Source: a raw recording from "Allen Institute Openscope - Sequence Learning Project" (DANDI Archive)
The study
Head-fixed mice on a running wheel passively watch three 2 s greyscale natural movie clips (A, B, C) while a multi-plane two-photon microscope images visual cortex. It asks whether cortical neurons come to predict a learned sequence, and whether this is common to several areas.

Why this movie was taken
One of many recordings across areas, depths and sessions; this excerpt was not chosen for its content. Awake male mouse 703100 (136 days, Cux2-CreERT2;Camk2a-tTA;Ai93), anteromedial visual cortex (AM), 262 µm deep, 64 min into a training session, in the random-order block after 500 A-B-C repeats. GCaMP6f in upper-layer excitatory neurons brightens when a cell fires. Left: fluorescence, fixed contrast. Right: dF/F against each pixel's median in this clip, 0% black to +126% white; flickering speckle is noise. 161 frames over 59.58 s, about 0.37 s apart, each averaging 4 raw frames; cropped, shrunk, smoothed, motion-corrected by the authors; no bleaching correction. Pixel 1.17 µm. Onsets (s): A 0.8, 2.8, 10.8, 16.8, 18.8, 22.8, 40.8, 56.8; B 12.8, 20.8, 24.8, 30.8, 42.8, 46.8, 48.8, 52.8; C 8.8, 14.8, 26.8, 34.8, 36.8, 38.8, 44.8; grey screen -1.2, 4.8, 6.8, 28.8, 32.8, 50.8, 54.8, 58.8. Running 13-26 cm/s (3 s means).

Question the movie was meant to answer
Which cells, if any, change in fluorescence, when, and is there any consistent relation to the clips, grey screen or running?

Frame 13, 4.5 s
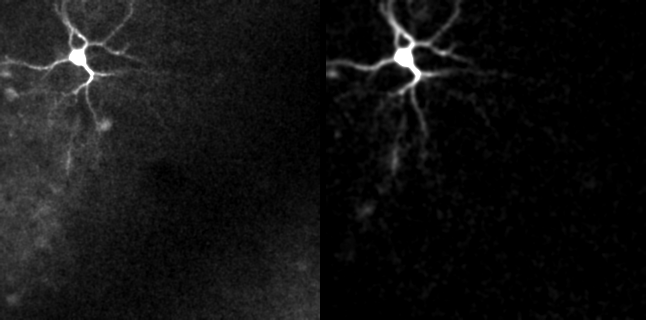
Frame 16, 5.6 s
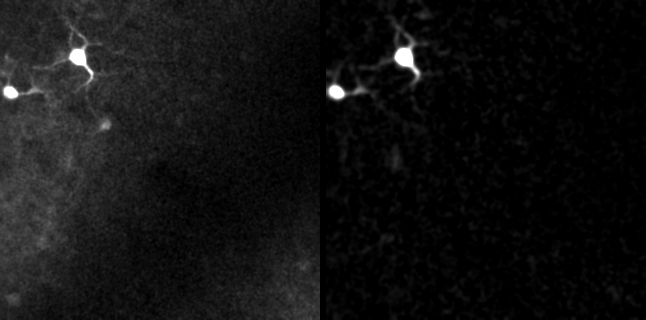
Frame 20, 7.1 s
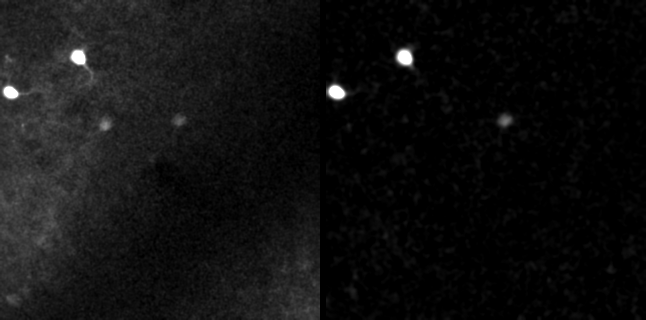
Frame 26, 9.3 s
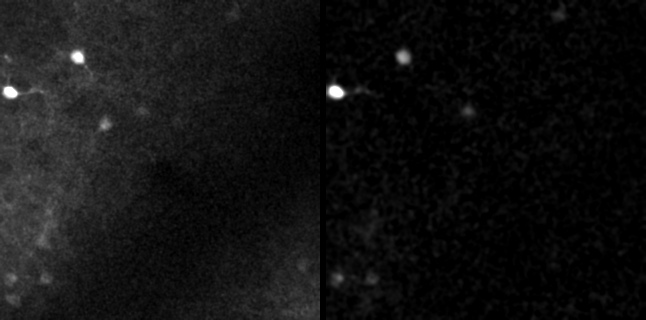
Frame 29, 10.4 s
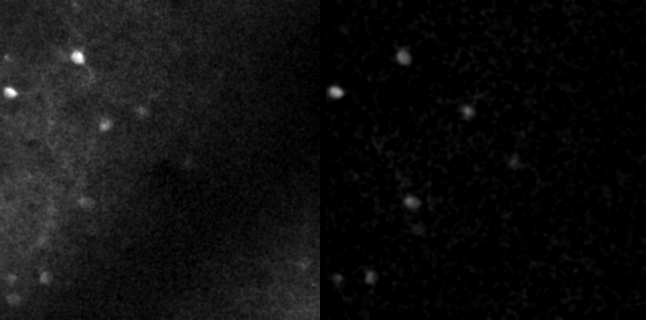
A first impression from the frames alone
Late-A firing continues when grey replaces the expected B, but stops when B arrives. In the frames and notes, this cell fires late in A in three trials. Around 4.8 s and 58.5 s A is followed by grey, and the soma and dendrite brighten a second time within about 0.4-0.8 s of the change (5.6 s, 59.6 s). At 24.2-24.6 s A is followed by B, its trained successor, and the dendritic signal is largely gone by 24.9 s. Renewed dendritic brightening needs new calcium entry. The notes call this an offset or rebound. After 500 A-B-C repeats, grey after A is also an omission of B, so an omission-like response, or suppression by B, is an unlisted reading. Only three trials bear on it, and the cell bursts in other contexts too.

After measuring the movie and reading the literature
One neuron's bursts after clip A, not repeated
A brain cell in a mouse trained on movie clips A-B-C fired strongly both times a blank screen replaced clip B in this minute, but three days later the same cell ignored two such blanks and fired in a blank after clip C instead, so these few trials do not show that it signals a missing B.

What could not be tested comes first. The claim is conditional: given late-A firing, does the cell fire again in grey but not in B? That needs many late-A trials split by successor, and the cell before training. I have four such trials over two sessions.

In this minute the fluorescence is largely as described. The dendrite brightens again after 2 of 2 A-to-grey changes and after 0 of 1 informative A-to-B change. In the first grey trial, though, nearly all the rise comes in the first grey frame, not late in A; in the second, the renewed rise is the last frame of the excerpt.

Could processing have made it? Averaging four raw frames cannot invent a burst, but it blurs timing to 0.37 s, enough to decide whether firing is late in A or early in grey. Cutting one minute from a long session could easily produce such a contrast. Movement and repeated frames were excluded; I used the projection only to find cells.

The same cell is recognisable three days later. There it was silent at 2 of 2 A-to-grey changes and burst for over a second in grey after C, where no B was due. Pooled, bursts follow 2 of 4 A-to-grey and 1 of 9 other clip-to-grey changes, one of the nine cut short. In both sessions it fires in other contexts too.

Several results go against my reading. The two A-to-grey bursts are the longest in this clip. Pooled shift tests remain low, at 0.008-0.012 for A-to-grey and 0.003-0.010 for any clip-to-grey, though the second session contributes almost nothing and the test was chosen after seeing the data. The silent later trials had no late-A firing, so they do not contradict the conditional claim. And the one late-A burst before B in that session also shows no renewed rise; its decay (0.66 +/- 0.11) overlaps that of this movie's A-to-B trial (0.51 +/- 0.18), so I cannot say that it carried on into B.

I therefore lower my confidence: variable bursting without a consistent tie to A-to-grey, about 62%; an unreliable offset response, 20%; late-A drive running over the edge, 12%; omission or suppression by B, 5%. What is seen is burst timing in one cell. Cause and mechanism are untested, and nothing here extends to AM neurons in general.

The nearest paper that I opened reports grey-period rebound without time-locked omission spikes in visual cortex. Raised activity when an element is omitted after sequence training is also reported, in V1, as are sparse, variable movie responses. No source paper was found. Nothing established is left as new.

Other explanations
1. Generic but unreliable offset or grey response (release from clip-driven suppression). About 20%. For: 3 of 13 clip->grey changes give a burst, after A and after C; pooled shift p 0.003-0.010. Against: 10 of 13 do not; B- or C->grey alone p 0.35-0.52.
2. Late-A drive: a late feature of A fires the cell and the burst runs over the edge. About 12%. For: late-A firing before both grey and B; in rec_16015656 the first B frame is still z 7.3 of 11.1. Against: that frame may be decay: ratio 0.66 +/- 0.11, main-movie A->B 0.51 +/- 0.18, four isolated main-movie peaks -0.09 to 0.40. Most A clips have no late burst.
3. Omission response to missing B, or suppression by B. About 5%. For: the conditional 2-of-2 against 0-of-2 pattern. Against: 0 of 2 A->grey in the later session; burst after C where no B was due; in the random block B is one of four possible successors, so the expectation may be fading (inference). Suppression by B is not needed, since bursts at 19.7, 23.1 and 39.5 s ended before any B.
4. Artefact, or light from the large cell active from 3.7 s. About 1%: the signal has this cell's own shape. It may add to the small frame-13 rise.

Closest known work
Nearest: PMC12094227 (passages opened). Same: visual cortical firing in grey after images, put down to rebound and temporal expectation; includes cells suppressed by images and active in grey. Differs: Neuropixels, change-detection task, ramping with no time-locked omission spikes.
PMC10849505 (passages opened). Same: L2/3 two-photon after sequence training, raised activity when an element is omitted. Differs: V1 gratings, omission by holding B on screen; only 1 of 107 B-responsive cells fired exclusively then.
PMC11787536 (passages opened). Excitatory cells in V1/LM overall did not respond to omissions, except middle-depth LM. Differs: other areas, task.
PMC8397750 (passages opened). Sparse, stochastic episodes in movie responses, with gain changing over weeks. Differs: V1, no omission.
PMC12953763 (abstract only). Omission responses differ from offset ones in auditory cortex.
Left as new: nothing established; only one AM cell's few trials with natural-movie clips.

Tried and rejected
Tests the claim needs that could not be run: enough late-A trials split by successor, late-A trials followed by A or C, and the same cell before training. 

Soma brightness as a timing signal: saturated, replaced by dendrite, halo and saturated-pixel count. Distal dendrite region: too noisy. 

Withdrawn from my first version: that the rec_16015656 A->B burst contradicts stopping by B. In one common region, its decay overlaps that of the main A->B trial. Also withdrawn: that the A->B burst was exactly as short as the others (3 frames against 1-2). 

Crude onset counts by transition in five random-order movies: main A->grey 1.62 against A->B 0.46 and B- or C->grey 1.0, but A->A 3.5; rec_16015656 0.34 against 0 (one A->B) and 0.63; the other three mixed. Few cells (6-40), not checked by hand, weak evidence either way. 

Running: only 3 s means, 23 and 19 cm/s near 4.8 s and 13 near 58.8 s; not tested as a cause.

